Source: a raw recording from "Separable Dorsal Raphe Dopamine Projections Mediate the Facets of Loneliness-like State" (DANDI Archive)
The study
The authors image central amygdala neurons with a head-mounted miniature microscope in freely moving DAT-Cre mice, to ask how dorsal raphe dopamine input and social isolation affect the way these neurons represent social and non-social stimuli. Mice were recorded group-housed, with or without red light on the dopamine axons, and after 24 h of isolation.

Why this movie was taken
It is one of many sessions, not chosen for what it shows, and may be uneventful. Male C401 (subordinate rank, P145) had been isolated for 24 h; its dopamine neurons express ChrimsonR, but the red light was off. Neurons express GCaMP7f and brighten when active. Left: spatially filtered fluorescence. Right: change from baseline (each pixel minus its 25th percentile in the clip). Any outer ring is the lens rim, which can flicker with motion; dark halos round active cells come from the filter. One-photon imaging through a GRIN lens; 200 frames, 0 to 59.7 s, each averaging 6 raw frames (about 0.3 s). The clip starts 7.4 min into a 16 min three-chamber test, by protocol with a juvenile mouse and an object present; approach times are not given. The authors filtered and motion-corrected the movie. Scale not recorded; the picture may be rotated or mirrored.

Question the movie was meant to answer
Which amygdala neurons, if any, change their activity during this minute, when, and where in the field?

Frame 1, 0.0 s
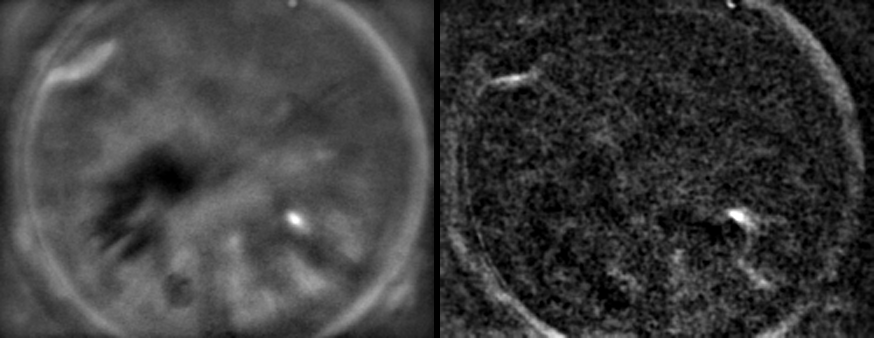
The central amygdala is a mostly GABAergic nucleus whose neurons inhibit one another locally and project to brainstem, hypothalamus and extended amygdala, helping to set responses to threat, reward and social cues. Dorsal raphe dopamine neurons innervate it, and their axons can also release other transmitters. Here that input is left unstimulated, so any activity reflects the isolated mouse's own state and surroundings. When a neuron spikes, calcium enters through voltage-gated channels and binds GCaMP7f, which brightens within a fraction of a second and dims more slowly as calcium is pumped out. The test is whether particular cells do this while the mouse explores a juvenile and an object.

At the start, one compact cell-sized source stands out above diffuse neuropil and out-of-focus fluorescence. It lies between the lens centre and rim, across the field from a branching shadow that is probably blood vessels absorbing light. This source is above its own baseline, so it may be a neuron that is already active. However, it has a dark flank and the lens rim is also raised, so a small tissue shift could supply part of that signal. The fainter patches nearby are equally ambiguous, and most of the field is near baseline, with no widespread activation.

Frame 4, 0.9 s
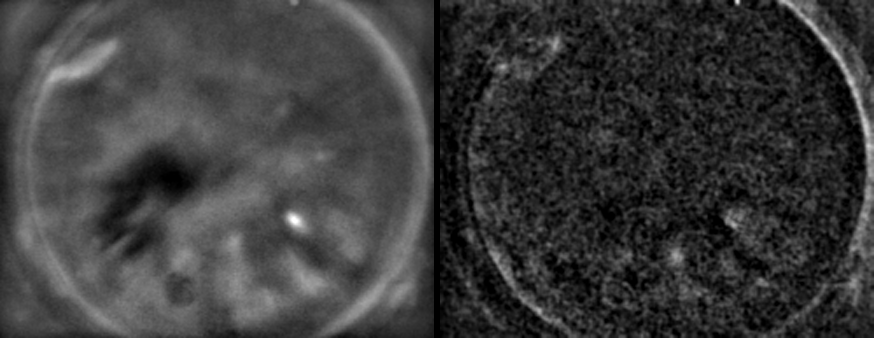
A neuron between the compact source and the round shadow (perhaps a vessel) near the rim is probably already active, while no cell clearly switches on over this first second. Its patch stays well above the noise from 0.0 to 0.9 s, is elongated at 0.3 s and compact at 0.9 s, and keeps its place while the rim shifts, so lingering calcium from firing just before or at the start of the clip explains it better than movement.

The compact source stays the brightest cell-sized spot in the filtered fluorescence, but its rise above baseline weakens after the first frame. GCaMP7f can lose much of a small transient in a few tenths of a second as calcium is cleared, so a neuron ending a brief burst is possible. Movement is the likelier main cause, because the residual signal changes from a spot to a ring-like patch to a streak, and the lens rim fades and then returns as a displaced arc. The source's brightness probably reflects high resting fluorescence, from strong indicator expression, good focus or tonic firing, which one second cannot separate.

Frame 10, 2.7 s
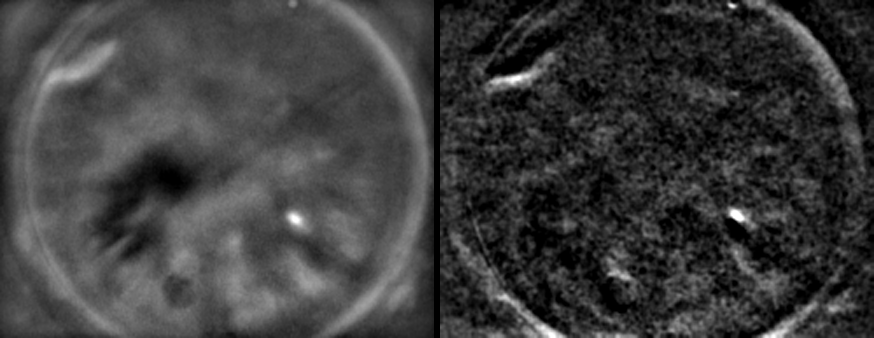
Two amygdala neurons probably respond weakly together: a soft patch beside the compact source, on the side toward the lens centre, and a broader one farther in the same direction both rise at 2.1 to 2.4 s and are still slightly raised at 2.7 s. A third soft patch, between the source and the rim, is raised at 2.1 to 2.4 s as well. Rim displacement is low then, and the two aligned patches exceed what similar displacement gives elsewhere in the clip, so movement explains them less easily. Their small, blurred rise would suit a few spikes in out-of-focus cells, driven by shared input or by chance together, and it does not build further.

The compact source gives a more spot-like signal at 2.4 s and a much stronger one at 2.7 s. That last jump is mainly brain movement under the lens: the source gains a bright flank beside a dark one while the rim and other fixed edges shift too. A coincident calcium rise cannot be excluded. The patch between the source and the round shadow is dimmer and less distinct than at 0.9 s, which fits calcium clearing after earlier firing.

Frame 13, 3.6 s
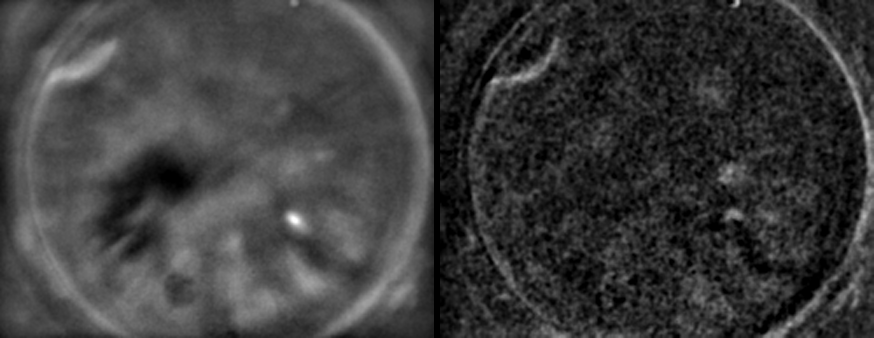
A neuron beside the compact source has probably begun to fire. A soft, roughly cell-sized patch, on the side away from the nearest rim, is faintly raised at 3.0 and 3.3 s and clearly brighter at 3.6 s. It has no dark flank, and the rim and vessel edges barely change between the last two frames, so movement explains it poorly. A build-up within about 0.3 to 0.6 s would fit calcium from several spikes accumulating in GCaMP7f, and its blurred outline suggests a cell below or above focus. The rise is still small and must continue or decay smoothly to be convincing. The broader, fainter patch farther in the same direction strengthens again at 3.6 s after a dip at 3.3 s, possibly a deeper cell or neuropil.

The compact source loses most of its 2.7 s signal, shrinking to a weak crescent as the rim's displacement subsides. This parallel recovery supports movement as the main cause of that jump.

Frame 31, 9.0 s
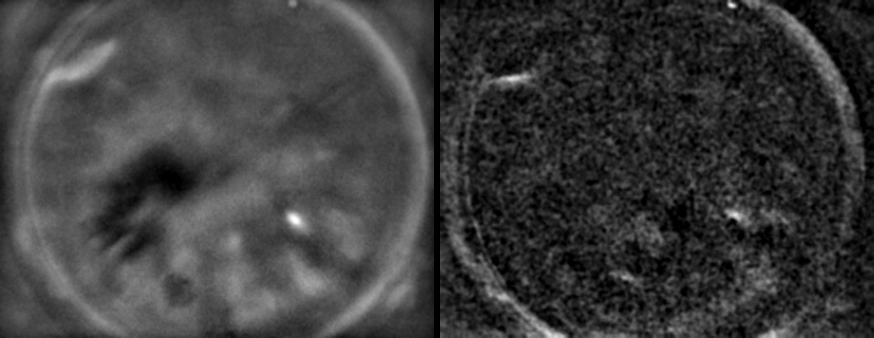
Two amygdala neurons fire almost together, giving the first convincing activity of the clip. The cell beside the compact source and the patch farther in the same direction, both faint at 3.6 s, climb steeply to a peak at about 4.2 s in the farther cell and 4.5 to 4.8 s in the nearer one, then lose half their signal in about 1.5 s and sink to faint remnants by 8.1 to 9.0 s. Both hold their place and rounded shape while the rim shifts, so this is calcium rather than movement. The farther patch, which I had left open as possible neuropil, now looks like an out-of-focus cell.

The rise over about a second suggests a burst of spikes. GCaMP7f usually dims within about a second after a few spikes, so the fade over 3 to 4 s probably reflects tapering firing or slow clearance of a large calcium load. Shared excitation or release from inhibition could align the two; their joint small rise at 2.1 to 2.4 s makes coincidence less likely, though not excluded. A thin streak beside the nearer cell at 4.5 s could be a process, but is unproven.

The compact source's streak at 9.0 s accompanies renewed rim displacement, so it is probably movement.

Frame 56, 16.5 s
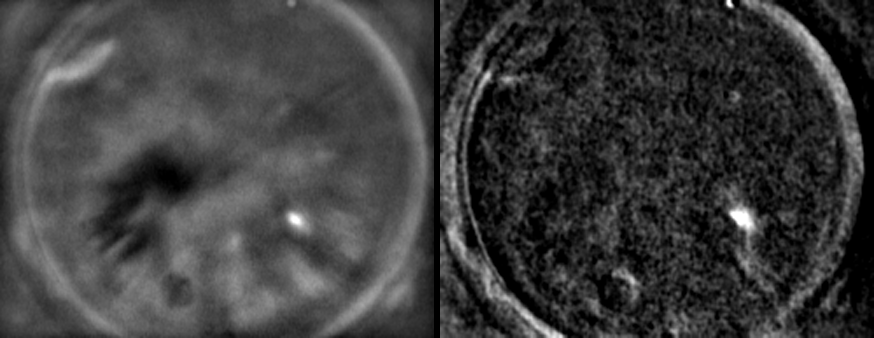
At least three amygdala neurons near the compact source fire in turn. The cell between the source and the round shadow goes first: its elongated patch rises from 10.2 s, peaks at about 10.8 s and fades over several seconds. A compact cell just lens-centre of the source then switches on at 12.0 s, within about 0.3 s, stays high to 13.5 s and declines through 14.4 s. Its spot keeps its place through modest and strong rim displacement, so a burst of spikes is the best explanation.

A soft, cell-sized patch on the side of the source away from the nearest rim, raised briefly at 9.9 to 10.2 s, returns at 13.8 s, peaks near 14.7 s and is fainter but present at 16.5 s. It lies closer to the source than the nearer member of the 4.5 s pair, which stays at baseline here, so it is probably a different, out-of-focus cell. The pair itself does not fire.

The compact source becomes much brighter at 15.0 to 16.5 s, and calcium may contribute: it fills out as a spot, unlike the dark-flanked streak at 11.4 s, which was movement, and it exceeds its signal at similar displacement elsewhere. However, the rim and fixed edges shift at the same time, so movement or defocus could still supply much of it.

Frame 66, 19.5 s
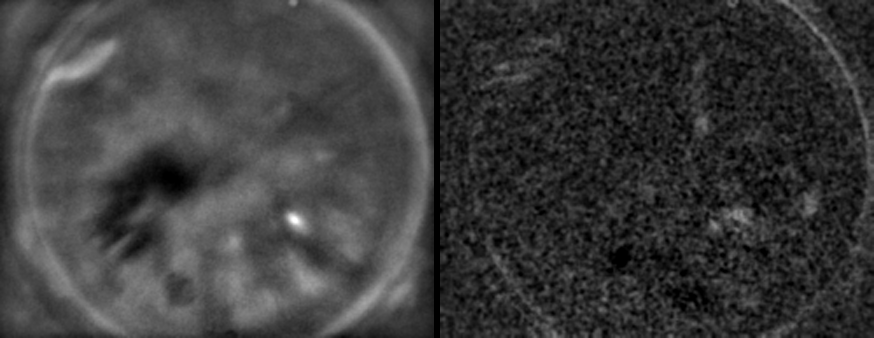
The compact cell just lens-centre of the source fires a second transient. Its signal rises between 18.0 and 18.6 s, where it forms a shoulder on the source's streak, and it is still faintly raised in place at 19.5 s when the tissue has settled. Movement probably distorts its shape, but the persistence at rest favours another short burst, about 6.6 s after the one at 12.0 s. The soft cell beside the source ends its episode: still visible at 16.5 and 17.1 s, it sinks close to the noise by about 18.0 s, fitting spikes ending and calcium being cleared.

The compact source is strongest at about 16.8 s, eases from 17.1 s while the rim is still displaced, then falls to a weak patch at 19.5 s as the rim and other fixed edges return to place. The last fall, and the dark flank at 18.6 and 18.9 s, are mainly movement; the earlier easing leaves room for a modest calcium contribution.

With the tissue steadier at 19.5 s, faint patches appear between the source and the nearest rim, and farther off in the opposite half of the field. These may be deeper cells starting to fire, but one frame cannot establish that.

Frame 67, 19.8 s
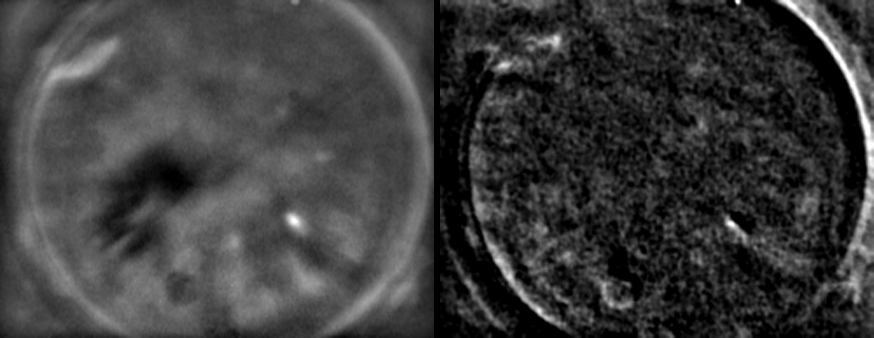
No amygdala neuron clearly begins a new transient in this 0.3 s; the brain mostly shifts under the lens, perhaps as the mouse moves its head. The compact source changes from a weak, soft patch to a bright streak with a dark flank, while the rim and the edge of the round shadow gain similar paired edges. Its own fluorescence looks almost unchanged, so displacement rather than calcium entry explains the jump.

The two faint patches noted at 19.5 s, one between the source and the nearest rim and one in the opposite half of the field, are both still detectable in about the same places. The one between source and rim holds at least its former strength and has no dark flank, which slightly favours a small calcium signal in an out-of-focus cell, perhaps from a few spikes. The other is more diffuse. A single step during a strong shift leaves firing in either unproven. The pair active at 4.5 s shows no clear new response.

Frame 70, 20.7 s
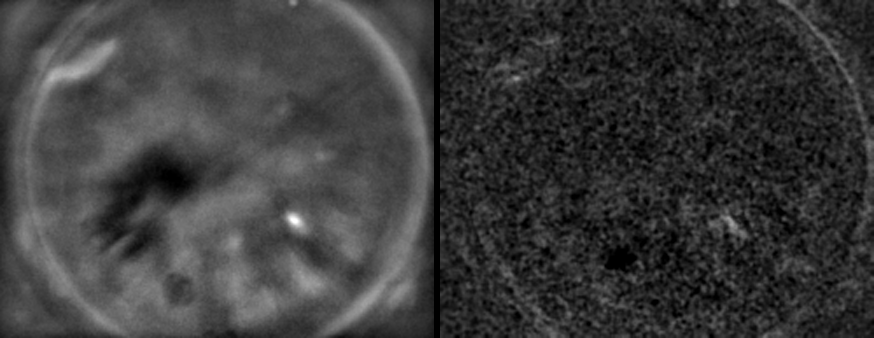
A deeper or out-of-focus neuron between the compact source and the nearest rim probably ends a small calcium transient. Its soft, cell-sized patch, first noted at 19.5 s, keeps its place through 20.4 s although the brain shifts and then settles, and it is mostly lost by 20.7 s. That persistence makes movement a weaker explanation, and roughly a second of signal would fit a few spikes followed by calcium clearance. The candidate in the opposite half of the field fades as the tissue settles, so it was probably movement.

The compact source's streak gives way to a soft, weak patch extending toward the lens centre, still faint at 20.7 s with the rim nearly at rest. It overlaps the compact cell active at 12.0 and 18.6 s, so a little remaining calcium there is possible; both members of the 4.5 s pair are at baseline.

A cell-sized area beside the round shadow stays below baseline even when still, perhaps a cell quieter now than in most of the clip, or a shift in the shadow.

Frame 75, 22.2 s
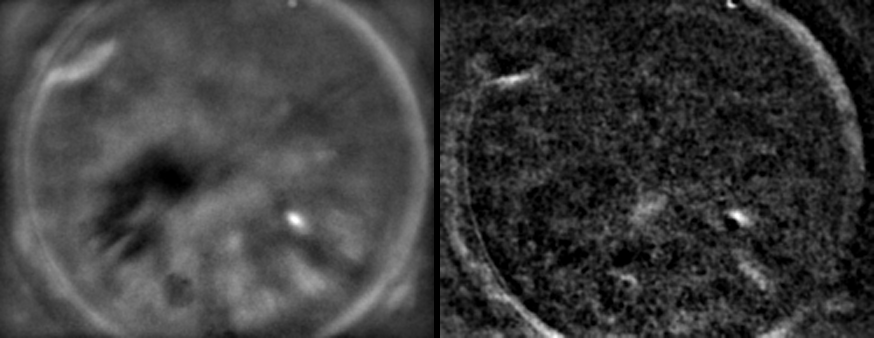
A neuron near the lens centre, between the vessel shadow and the compact source, begins a modest but clear transient. Its soft patch emerges at 21.9 s and keeps its place at 22.2 s, though the rim shift reverses between those frames and the patch has no dark flank. Onset within about 0.3 to 0.6 s fits a few spikes in an out-of-focus cell. It lies far from both members of the 4.5 s pair, neither of which responds, so it is a separate cell.

A second, elongated patch between the compact source and the nearest rim appears at the same time and also survives the reversal. It is brighter than similar displacement usually makes it, so some calcium is possible, but it lies along the edge of the dark stripe, where movement clearly contributes. It is not the site raised at 19.5 to 20.4 s, which lies well away along the rim.

The compact source's jumps at 21.0, 21.3 and 22.2 s are mainly movement, with its dark flank changing sides. The dip beside the round shadow persists to 22.2 s, beside a bright edge made by displacement.

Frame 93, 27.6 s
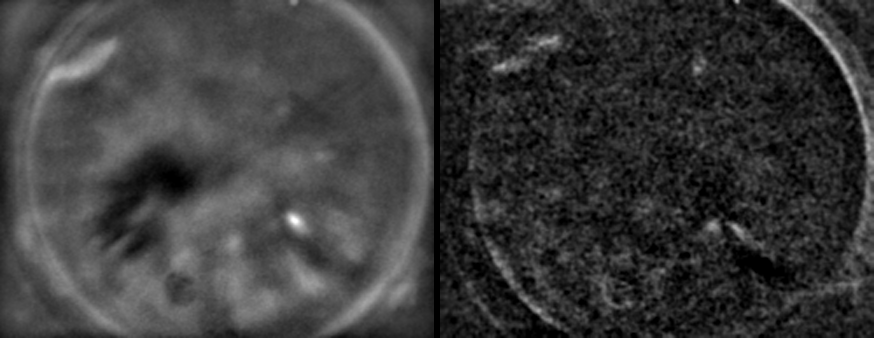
The compact cell just lens-centre of the source fires a clear transient. It is distinct at 27.0 s with the tissue almost at rest, brightest at 27.3 s and still present at 27.6 s while the brain shifts, so calcium from a burst explains it far better than movement. This is its third transient, after 12.0 and 18.6 s; the 4.5 s pair stays quiet.

The neuron near the lens centre winds down its modest transient: it is fainter by 23.1 s, still over half its peak at 24.0 s and mostly gone by 24.9 to 25.8 s, fitting a few spikes followed by clearance. The cell between the source and the round shadow probably gives a small response from 22.8 to 24.6 s, and a patch beside the shadow rises between 23 and 26 s, though the shadow's moving edge blurs that reading.

The elongated patch between the source and the nearest rim may include some calcium to about 24.0 s; after that it follows displacement and largely disappears at 26.7 s as the tissue settles. A small spot in the half of the field opposite the source strengthens from 26.7 to 27.6 s without a dark flank, but is barely above what movement gives.

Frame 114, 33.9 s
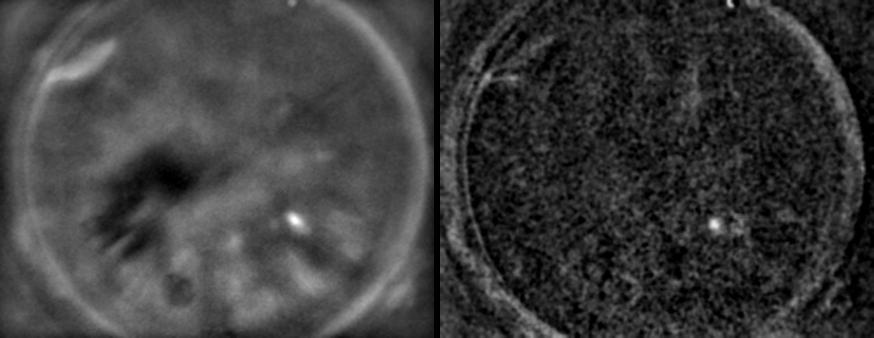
The neuron just lens-centre of the compact source fires its strongest transient so far, the most convincing since the pair at 4.5 s. Its soma, near its resting level at 31.2 to 31.8 s, is bright by 32.1 s and at its peak by 32.4 s; it stays high to 33.0 s and is somewhat dimmer at 33.9 s. It keeps its place and shape while the rim goes from nearly at rest to strongly displaced, so movement explains it poorly. The rise within about 0.3 to 0.6 s suggests a tight burst of spikes, and the sustained level suggests firing continues or calcium clears slowly.

The 27.3 s response of the same cell decays slowly, still weakly visible at 29.7 s, so this neuron fires repeatedly, at intervals of roughly 5 to 8 s. It is compact, near focus and well separated from the 4.5 s pair, both of which stay quiet.

The spot in the opposite half of the field brightens with the rim shift, as at 30.6 s, so movement contributes; it also stays slightly raised when displacement is small, so weak firing there is not excluded. The compact source's streaks at 28.8 to 31.8 s are probably movement.

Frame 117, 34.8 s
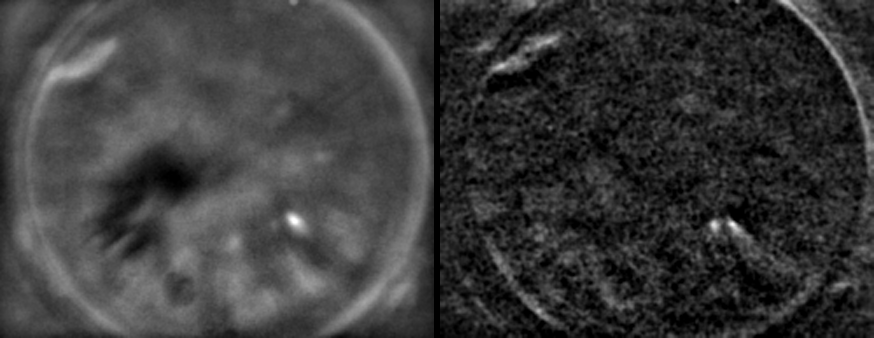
The neuron just lens-centre of the compact source is probably in the decay phase of its transient. Its soma is clearly dimmer by 34.2 s than at 33.9 s, then stays raised in the same place through 34.8 s. The drop fits calcium being cleared after the burst, and the lingering signal could reflect a few further spikes or slow clearance. The tissue shifts between 33.9 and 34.2 s, however, so part of both the drop and the remainder may be movement.

The compact source's bright streak appears in that same step, with a dark flank and matching changes at the rim and the stripe beside it. Movement therefore explains it better than a second neuron joining in.

A soft patch beyond the lens centre, in the half of the field away from the round shadow, persists from 33.9 to 34.8 s, strongest at about 34.2 s and only slightly weaker at the end. Its persistence through the shift suggests weak activity in an out-of-focus cell or neuropil, but its outline varies from streak to patch, so this remains uncertain.

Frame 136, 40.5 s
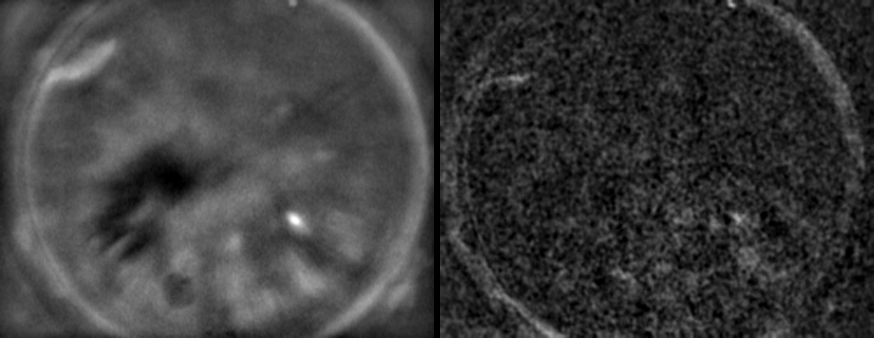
The neuron just lens-centre of the compact source finishes its transient slowly. Its soma, still distinct at 34.8 s, dims by 35.7 and 36.6 s, stays weakly raised in place to 38.7 s, and is down to roughly a third of its peak, faint but still detectable, at 39.6 to 40.5 s. GCaMP7f after one short burst would usually fade sooner, so a tail of several seconds probably means sparse continued spiking or slow clearance, although displacement may supply some of it.

A fainter patch a little farther toward the lens centre, seen from 36.6 to 38.7 s, could be weak activity in a blurred cell or neuropil, but it hardly exceeds the noise. Both members of the 4.5 s pair remain quiet.

The compact source's streak shrinks with its dark flank, then returns in a new orientation at 39.6 s as the rim shifts, so it remains mainly movement. A soft patch between it and the nearest rim is part of that streak at 39.6 s but stands alone at 40.5 s. It is not the site raised at 19.5 to 20.4 s, and the nearby stripe's edge makes activity there uncertain.

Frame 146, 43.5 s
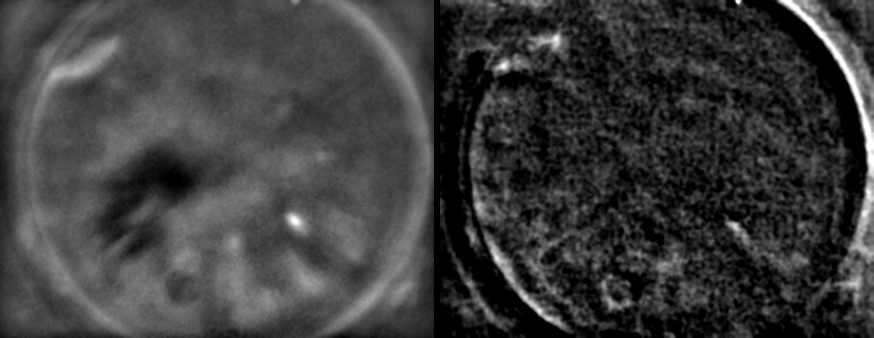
The neuron between the compact source and the round shadow fires a probable transient, well separated from the lens-centre cell that was active at 32 to 34 s. Its signal, near baseline at 40.5 s, appears at 40.8 s, is strongest at 41.4 to 41.7 s and declines only slowly, still above half its peak at 43.5 s. The rim is only weakly displaced through the peak, so calcium entry from a burst, followed by slow clearance or tapering spikes, explains this better than movement. Its elongated shape could be a blurred soma with a process, or two overlapping cells. The same place brightened near 0.3, 10.8 and 24 s, so this cell is probably active repeatedly.

The compact source and a soft extension toward the nearest rim brighten over the same second, without a dark flank and with the rim nearly still at 42.0 s. The source itself, or a cell beside it, may also fire; shared input is possible. Its streak at 43.5 s, like the ring around the round shadow, comes with a large shift and is mainly movement.

A faint patch in the opposite half at 42.6 and 42.9 s survives a change in displacement and lies where one appeared at 34 s, so weak out-of-focus firing is possible.

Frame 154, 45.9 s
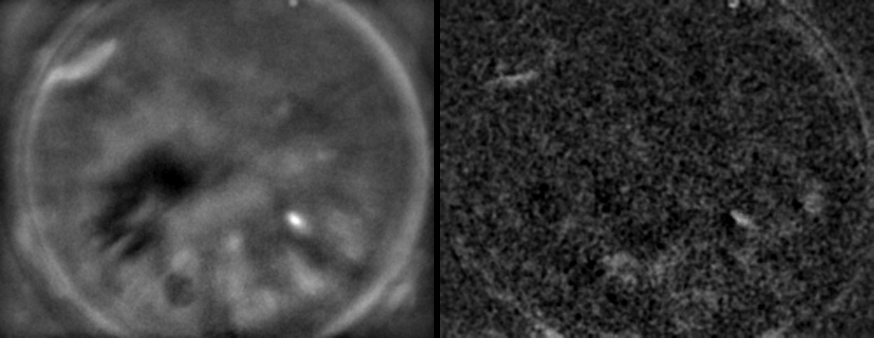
A neuron between the compact source and the lens rim has probably begun a small transient. Its soft, cell-sized patch, barely raised at 45.3 s, appears by 45.6 s and is in the same place at 45.9 s, while the rim goes from strongly displaced to nearly at rest. Movement explains that poorly; a few spikes in an out-of-focus cell fit better. It lies where the patch at 19.5 to 20.4 s appeared, so the same cell is probably responding again.

The cell between the compact source and the round shadow stays raised from its 41 s transient, at about half its peak or a little more, with its elongated patch clearest at 44.4 s. That fits sparse continued spiking or slow clearance. A separate patch beside the round shadow strengthens gradually from 43.2 to 45.9 s and is clearest when the tissue is nearly still, so slow activation of another cell is likely, although the shadow's moving edge lies close by.

The compact source's dark-flanked streak remains mainly movement through 45.6 s, but some signal persists as the tissue settles, so slight calcium is possible.

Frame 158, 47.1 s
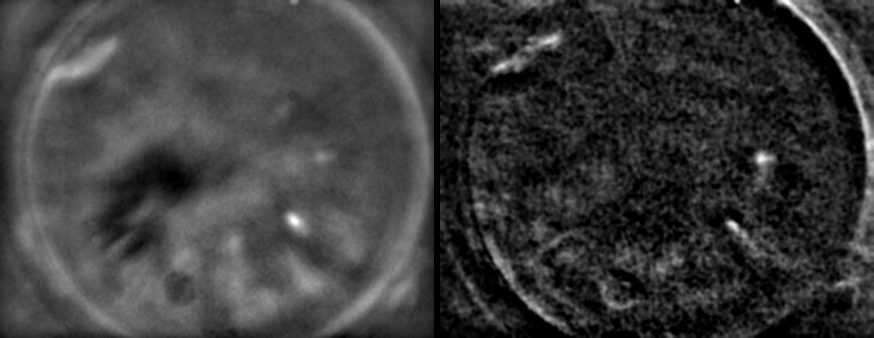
A neuron about midway between the lens centre and the rim, well separated from the compact source, begins a clear transient. Its soma is only a trace at 46.5 s, distinct at 46.8 s and much brighter at 47.1 s. It was already rising in place at 46.8 s, before the strong rim shift, so calcium from a burst of spikes is the best explanation, although movement may exaggerate the last step. The dark area beside it is probably mostly filter halo. A faint extension toward the compact source could be a process or a second, blurred cell.

The cell between the compact source and the rim ends its small transient: its patch fades through 46.2 and 46.5 s and is lost by 46.8 s, fitting a few spikes followed by calcium clearance. The patch beside the round shadow persists weakly to 46.8 s, so slight firing there is somewhat more likely.

The compact source falls to near baseline by 46.8 s; its streak at 47.1 s, like the ring around the round shadow, is mainly movement.

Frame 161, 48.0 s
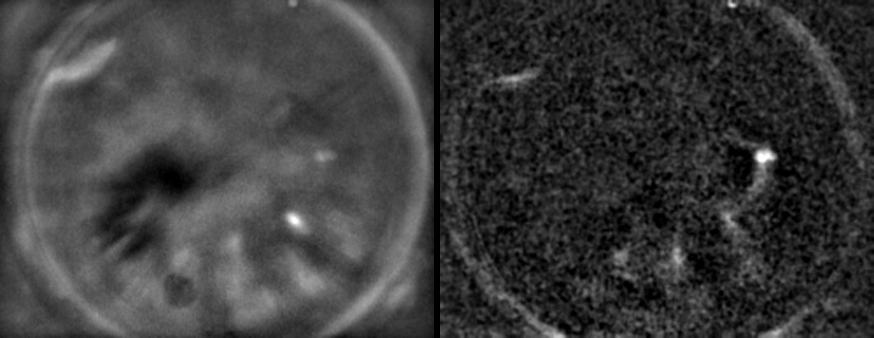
The neuron midway between the lens centre and rim keeps firing, and its transient is now among the most convincing of the clip. Its soma brightens through 47.4 and 47.7 s and stays high at 48.0 s while the rim's displacement falls steeply, so movement contributed less to the 47.1 s step than I allowed. A rise lasting about a second and then levelling suggests sustained spiking, with calcium entry now roughly matching clearance. A curved extension toward the compact source becomes more continuous as the tissue settles. It is probably a dendrite loading with calcium, although an out-of-focus cell or the edge of the filter halo could supply part of it. The soma's two lobes could be a cell body with a thick process, or two adjoining cells.

The cell between the compact source and the round shadow fires again, at least as strongly as at 41 s: its elongated patch rises from 47.1 s, peaks at 47.7 s and is thinner by 48.0 s. Its rise overlaps that of the midway neuron, so shared input is possible. A weaker patch beside the shadow holds its place as the tissue moves and settles, so activity there is likely too. The compact source's streak shrinks with the displacement, as movement predicts.

